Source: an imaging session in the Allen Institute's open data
# Informative inputs, sparse output: one superficial neuron in mouse visual cortex

The neuron described here was told a great deal about what the mouse was seeing, and answered only rarely. Glutamate released onto a small sample of its synapses, taken together, was enough to identify the orientation of a moving grating on 97% of single presentations. Its cell body, averaged over the session, was no more active during gratings than during a blank screen: about six calcium events per minute in both.

Two things may help explain that flat average. The first is that the inputs disagreed. Some synapses gave a brief burst to one orientation, neighbours a few micrometres away released steadily to the perpendicular one, and others released less whenever a grating appeared. The second is that the neuron changed. About ten minutes in, as the mouse apparently became restless, the cell almost stopped producing events between gratings and went on producing them during gratings.

All of this comes from one cell in one mouse. Findings from other work, and guesses, are marked as such.

## The cell and the experiment

An excitatory neuron in the upper layers of cortex carries thousands of excitatory synapses. Each receives glutamate from an axon that belongs to a nearby cell, the thalamus or another cortical area. The neuron combines these inputs with inhibition and fires only occasionally. Most recordings see either the inputs or the output. This one saw both.

The cell carried two fluorescent sensors. A fast green one, iGluSnFR4f, reported glutamate arriving on its dendrites. In published work this sensor detects single vesicles and resolves orientation-tuned signals at individual spines (Nature Methods, 2025, PMC12904790). A red one, jRGECO1a, reported calcium in the cell body, a stand-in for firing that favours bursts and may miss lone spikes.

The cell body lay roughly 100 µm below the surface of the visual cortex of a four-month-old male mouse. Its depth and spiny dendrites suggest a pyramidal cell at the top of layer 2. A SLAP2 two-photon microscope followed 119 release sites in the plane of the cell body, probably mostly on basal dendrites, and 108 on branches about 30 µm higher. The upper branches were targeted as part of the same cell, but no tracing confirms it. A site usually stands for one synapse, though close neighbours can share signal.

For about 21 minutes the head-fixed mouse watched full-screen gratings drifting at two cycles per second. Each lasted two seconds, with a one-second blank between, and each of eight directions appeared 50 times. Opposite directions share an orientation, so "0°" below covers drift at 0° and 180°, and likewise for 45°, 90° and 135°. Glutamate signals are given as percentage changes in fluorescence, which is not the same as synaptic current. Running and pupil size were not available, so bouts of brain motion are the only sign of what the mouse was doing.

## The dendrites received every orientation, finely mixed

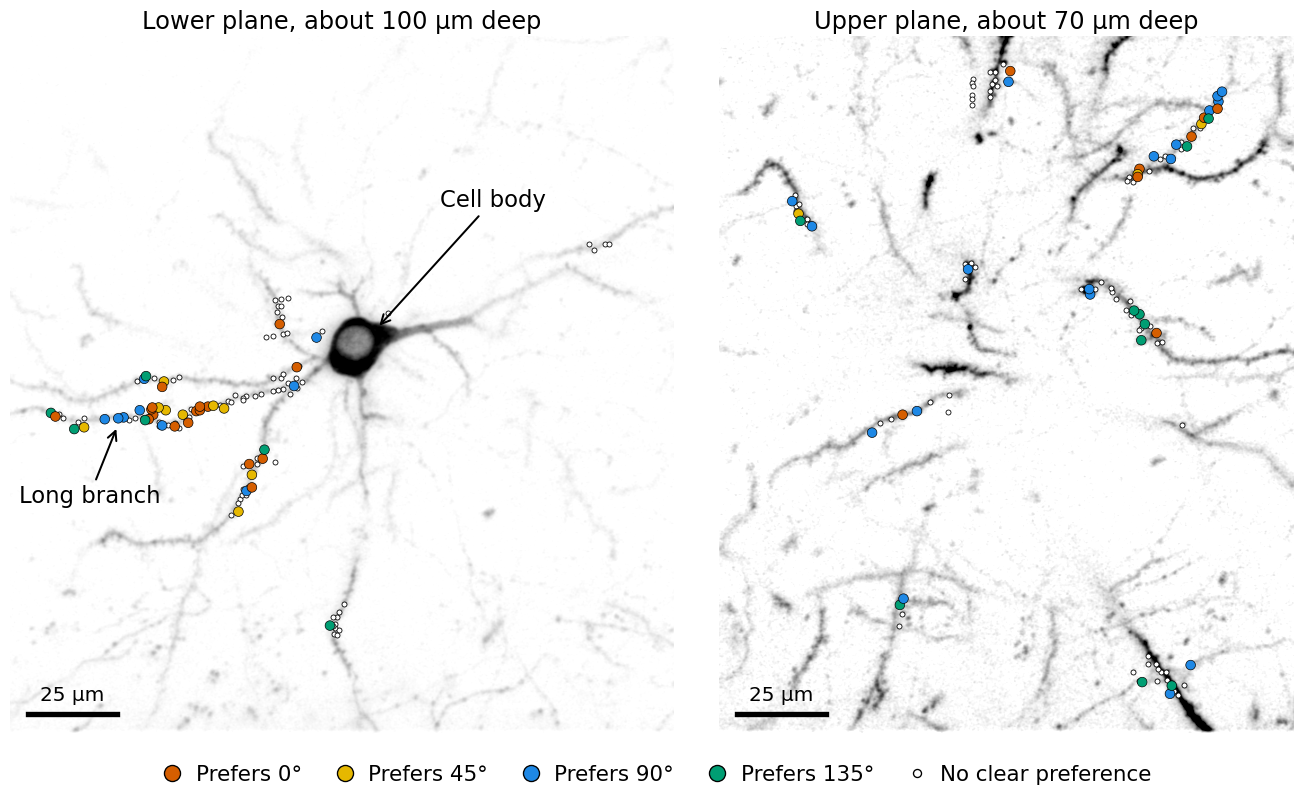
The map shows the release sites on the dendrites, coloured by preferred orientation. Gratings raised glutamate at 55 of the 227 sites (24%) and lowered it at 21 (9%). Eighty sites (35%) distinguished among directions. These groups overlap, and 111 sites belonged to at least one. The counts include only sites that still responded once slow brightness changes shared across the image were discounted. They are probably underestimates, because many sites were dim.

Together the sites identified the exact direction on 80% of held-out presentations, where guessing gives 12.5%. Most errors were confusions between opposite directions. Leaving out movement bouts made no difference (79%). The accuracy came from pooling: a typical tuned site alone identified orientation on only 31% of presentations, where guessing gives 25%, and the best on 56%.

Preferences held through the session. Sites that were tuned in the first half shifted their preferred orientation by a median of 10° in the second, and 86% stayed within 22.5°. The shapes of the tuning curves drifted slightly more than noise would explain: the two halves correlated at 0.72, against 0.79 for random halves.

Position along a branch said almost nothing about preference. The tuning curves of sites less than 2 µm apart correlated at 0.37. That fell to 0.09 at 2–5 µm, within the range of chance, and was near zero at greater distances. Sites on different branches correlated at 0.03. The likeness of the closest neighbours survived the removal of obvious duplicates (0.26), but at that distance shared light or spreading glutamate could still produce it.

Such mixing is the established picture in mouse visual cortex, where cells with different preferences are themselves intermingled. A dendrite probably collects from whichever suitable axons pass within reach. The drive was far from evenly shared, however. Five sites supplied over a third of the summed increase at all 55 driven sites.

## Neighbouring synapses kept different time

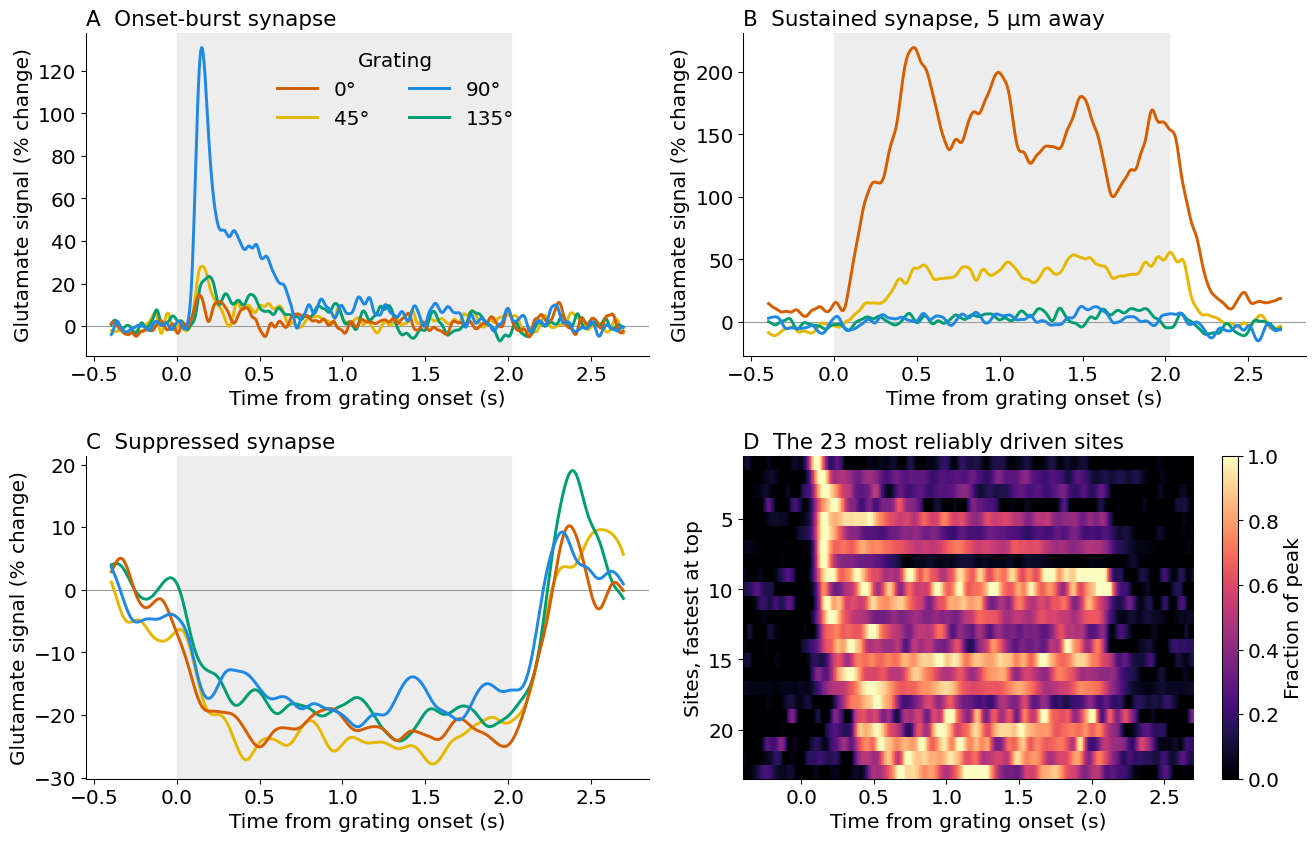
Panels A and B show two synapses 5 µm apart on the long branch marked on the map. Grey shading marks the grating. The first answered a 90° grating with a burst that peaked more than 130% above baseline, 150 ms after onset. The burst stayed above half height for only 90 ms. From half a second onward the signal averaged 8%, although the grating was still drifting. The second synapse ignored 90°. Its response to 0° built over half a second and lasted until the grating ended, averaging 170% for its best direction.

Panel D shows that these two belong to a broad range. Among the 23 most reliably driven sites, 14 reached half their peak within 60–150 ms, and the other nine took 215–560 ms. The order was a fixed property of the sites, repeating between odd and even repeats with a rank correlation of 0.93. Fast sites faded more, keeping a median of 46% of their peak late in the grating, against 70% for slow sites. Depth made no clear difference, with median times of about 135 ms in the lower plane and 140 ms in the upper.

Some inputs also followed the individual bars. At 44 sites, release rose and fell in step with the two-per-second cycle, as the ripple in panel B shows. No site locked to control frequencies just above or below it. These axons keep information about where the light and dark bars lie, as simple cells and thalamic relay cells do.

The recording cannot name the source of any axon. A brief burst could come from a presynaptic cell that is quickly inhibited, or from a terminal that runs short of vesicles. A slow build-up could reflect recurrent cortical activity or a synapse that strengthens with use. Sensor kinetics are an unlikely cause, since the same sensor on the same branch reported both patterns.

## One responsive input in four was turned down by gratings

Panel C above shows the opposite kind of synapse. Its glutamate fell by about a fifth when a grating appeared, stayed low, and recovered with the blank screen. Its axon must therefore have been releasing while there was nothing to see.

Suppressed sites made up 21 of the 76 whose average signal changed with gratings. Their median fall was 4–5%, and the three strongest fell by about 20%. Two thirds of them were below baseline for all eight directions. Suppression was as prompt as excitation: it was half complete at about 95 ms, while the driven sites as a group reached half their rise at 115 ms. That is too fast for blood vessels to dim the image. Twenty of the 21 remained suppressed when movement bouts were left out. A few overshot when the grating ended, but this rebound was not general.

The withdrawal was large enough to matter. It cancelled 36% of the summed increase at driven sites, or 47% with shared brightness changes discounted. The offset was larger in the upper plane (59%) than in the lower (19%). That contrast leans on the three strongest suppressed sites, all on upper branches, and the numbers of suppressed sites in the two planes (13 and 8) did not differ reliably.

Cells that are suppressed by contrast are known in the mouse retina, thalamus and cortex, and they are plausible sources. Ordinary cortical cells silenced by a full-screen pattern would look similar. In either case, a grating partly exchanges one set of active excitatory inputs for another, so the total rises less than the driven synapses alone would suggest.

## A few synapses reversed the preference of the summed input

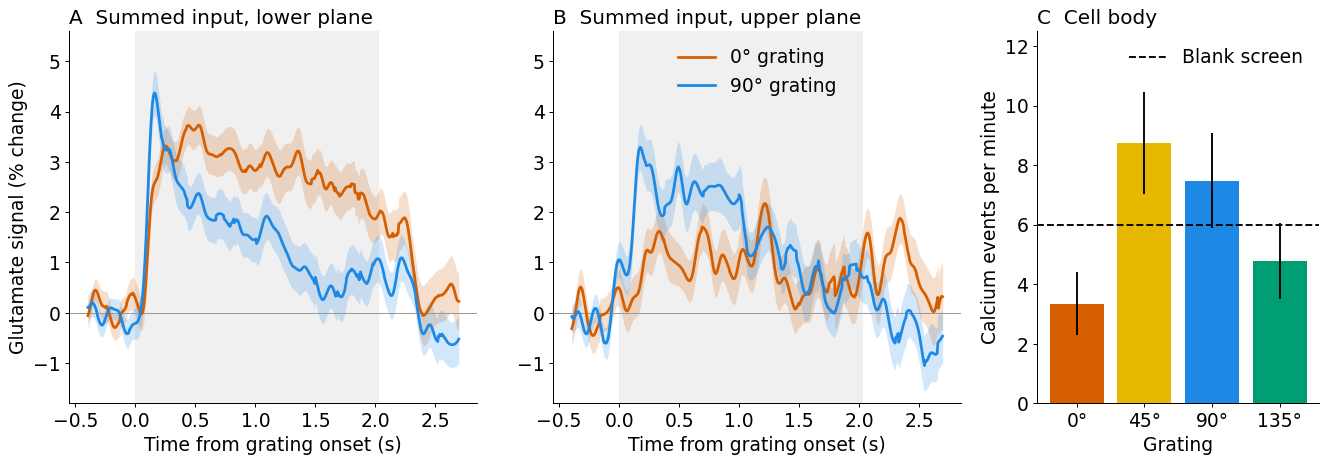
Because synapses differed in both timing and tuning, their summed fluorescence had no single preferred orientation. In the lower plane (panel A; bands show standard errors), the signal 80–200 ms after onset was twice as large for 90° as for 0°: 3.8% against 1.9%. From half a second onward the order was reversed, with 2.8% for 0° and 1.2% for 90°. The two oblique gratings led at neither time. Both differences were reliable (p ≈ 0.001). Both appeared in each half of the session, held when the brain was still, and survived discounting shared brightness changes.

The upper branches (panel B) also began by favouring 90°, at 2.4% against 0.3%, but never swung to 0°. Their individual sites leaned the same way, though the difference between planes is only suggestive. Of 39 tuned upper sites, 18 preferred 90° and 8 preferred 0°. Of 41 lower sites, 9 preferred 90° and 17 preferred 0°. Across both planes the early input favoured 90° almost threefold, and the later input did not distinguish the two orientations.

Very few synapses produced the reversal. The early bias came from three spots that burst for 90°, two of them 12 µm apart on the long branch and one in the upper plane. Without them it vanished. Their burst sizes varied independently from trial to trial (correlations of 0.04 or less), which gives no sign that they shared an axon. The late bias in the lower plane came largely from two adjacent sustained synapses, and was no longer reliable without them.

Bright sites count most in this sum. With every lower site counted equally, the late lead of 0° remained, but the early lead of 90° shrank to 3.8% against 3.2% and was no longer reliable. The reversal therefore need not hold for the current reaching the cell body, or for the whole dendritic tree. It shows how a handful of strong terminals can set the apparent preference of a sample of more than a hundred sites, and how that preference depends on when one looks.

## The cell body did not follow its steadiest input

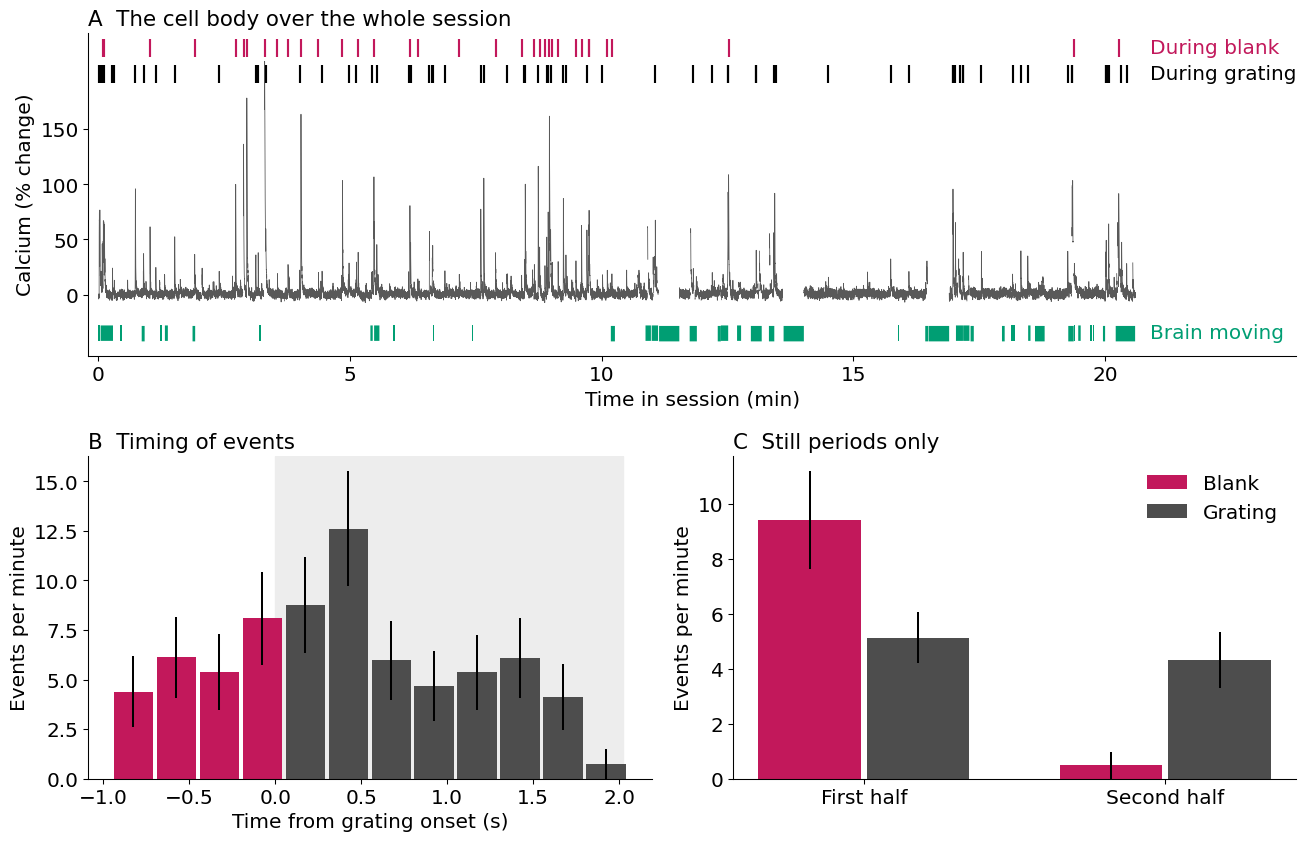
The cell body produced 107 calcium events in about 18 minutes of usable recording, with a median size of 34% (panel A). Only 16% of gratings were accompanied by an event, and the three largest events all began during blanks. The rate was 6.1 per minute during gratings and 6.0 between them.

Gratings did affect when the cell fired (panel B). In the first half second the rate was 10.7 per minute, against 5.1 at all other times (p = 0.001), a contrast that came mostly from the second half of the session. The rate then fell back, although glutamate at the sustained synapses stayed high.

The cell had a modest orientation preference, as panel C of the previous figure shows. It gave 10 events to 0°, 26 to 45°, 22 to 90° and 14 to 135°, which points to a preference near 70°. Looser and stricter definitions of an event gave the same angle (p = 0.001–0.02). The response to 90° was mostly confined to the first half of the session. Events were too rare to say much about a single presentation: the cell body's signal identified direction no better than guessing, and orientation on 29% of presentations, much like one typical tuned synapse.

The output did not copy the sampled input. The lower dendrites received their strongest sustained release for 0°, which drew the fewest events. Nor does the preference seem to come from the 90° onset bursts. It was, if anything, clearer after the first half second, when three quarters of events went to 45° or 90°.

One guess for the extra events at onset is that the cell responds to an abrupt rise in excitation before inhibition catches up. Inhibition was not measured, and two observations argue against a simple version of that guess. The early events typically came about 320 ms after onset, well after the glutamate bursts had peaked. And the summed input showed no clear extra rise in the 300 to 75 ms before an event. It did rise by about 2% during the event itself, but light from the calcium sensor could contribute to that. The synapses that triggered firing were probably mostly out of view. Other work also suggests that no one branch dictates the output: layer 2/3 cells largely kept their orientation tuning after the apical tuft or up to two basal dendrites were cut away (Nature Communications, 2019, PMC6879601).

## Halfway through, the cell became almost quiet between gratings

The coloured ticks in panel A of the last figure show the most unexpected result. The cell produced 32 events during blanks in the first half of the session and 3 in the second. Its rate during gratings did not change, at 6.1 and then 6.0 per minute.

The same held when only still periods were counted (panel C). The blank-screen rate fell from 9.4 to 0.5 per minute, while the grating rate went from 5.1 to 4.3. This change was noticed after the fact, but it remained unlikely by chance when the freedom to choose a dividing point was allowed for (p ≈ 0.01). The sensors faded by about a fifth over the session, but fading should have hidden events during gratings and blanks alike.

So a cell that began by responding at least as much to a blank screen as to a grating ended by responding almost only to gratings, though lone spikes may have continued unseen. It became a better reporter of a grating's presence by losing its background activity. Its sampled visual drive did not measurably strengthen: in still periods the driven sites responded by 6.7% in the first half and 7.2% in the second. The dip at suppressed sites became slightly shallower, from 7.3% to 5.7%. That would fit less release during blanks, but it is a small effect beside the change in output.

The change coincided with more brain motion. Movement bouts took up 9% of the first half and 36% of the second, or 27% without the three gaps in panel A, which were probably lost to motion. Other work has found that arousal lowers spontaneous firing in mouse visual cortex, while locomotion raises visual responses (Vinck and colleagues, Neuron, 2015). The likeliest guess is that the mouse became more alert and stayed so between bouts, which removed the slow network surges that make cells burst spontaneously. With a single transition and no pupil measurement, an effect of repeated stimulation or of the imaging itself cannot be excluded.

## During movement, a few strong inputs grew stronger

The response of the driven sites was 9.2% on presentations with brain motion and 6.9% on still ones. The gain was very uneven. Three strong synapses on the long branch roughly doubled their responses, an effect that held when grating direction and time in the session were allowed for (each p < 0.001). They supplied over half of the gain, and the median driven site did not change. Neither the dip at suppressed sites nor the response summed over all sites changed reliably.

The cell body produced 12.1 events per minute during movement and 5.1 during stillness. Events above the median size were also about twice as frequent (5.8 against 2.6 per minute), while the very largest were too few to compare. Motion makes events harder to measure, so the size of this increase is uncertain.

Running is known to increase visual responses in mouse cortex. If these bouts were running, part of that increase may already have happened before the signal reached this neuron, because more glutamate was arriving at a few of its strongest synapses. The loss of background events seems to be a separate process, since it persisted while the brain was still and the visual drive was unchanged. For this cell, whether an event signalled a grating depended heavily on the period of the session, while the synapses delivered nearly the same description of the stimulus throughout.

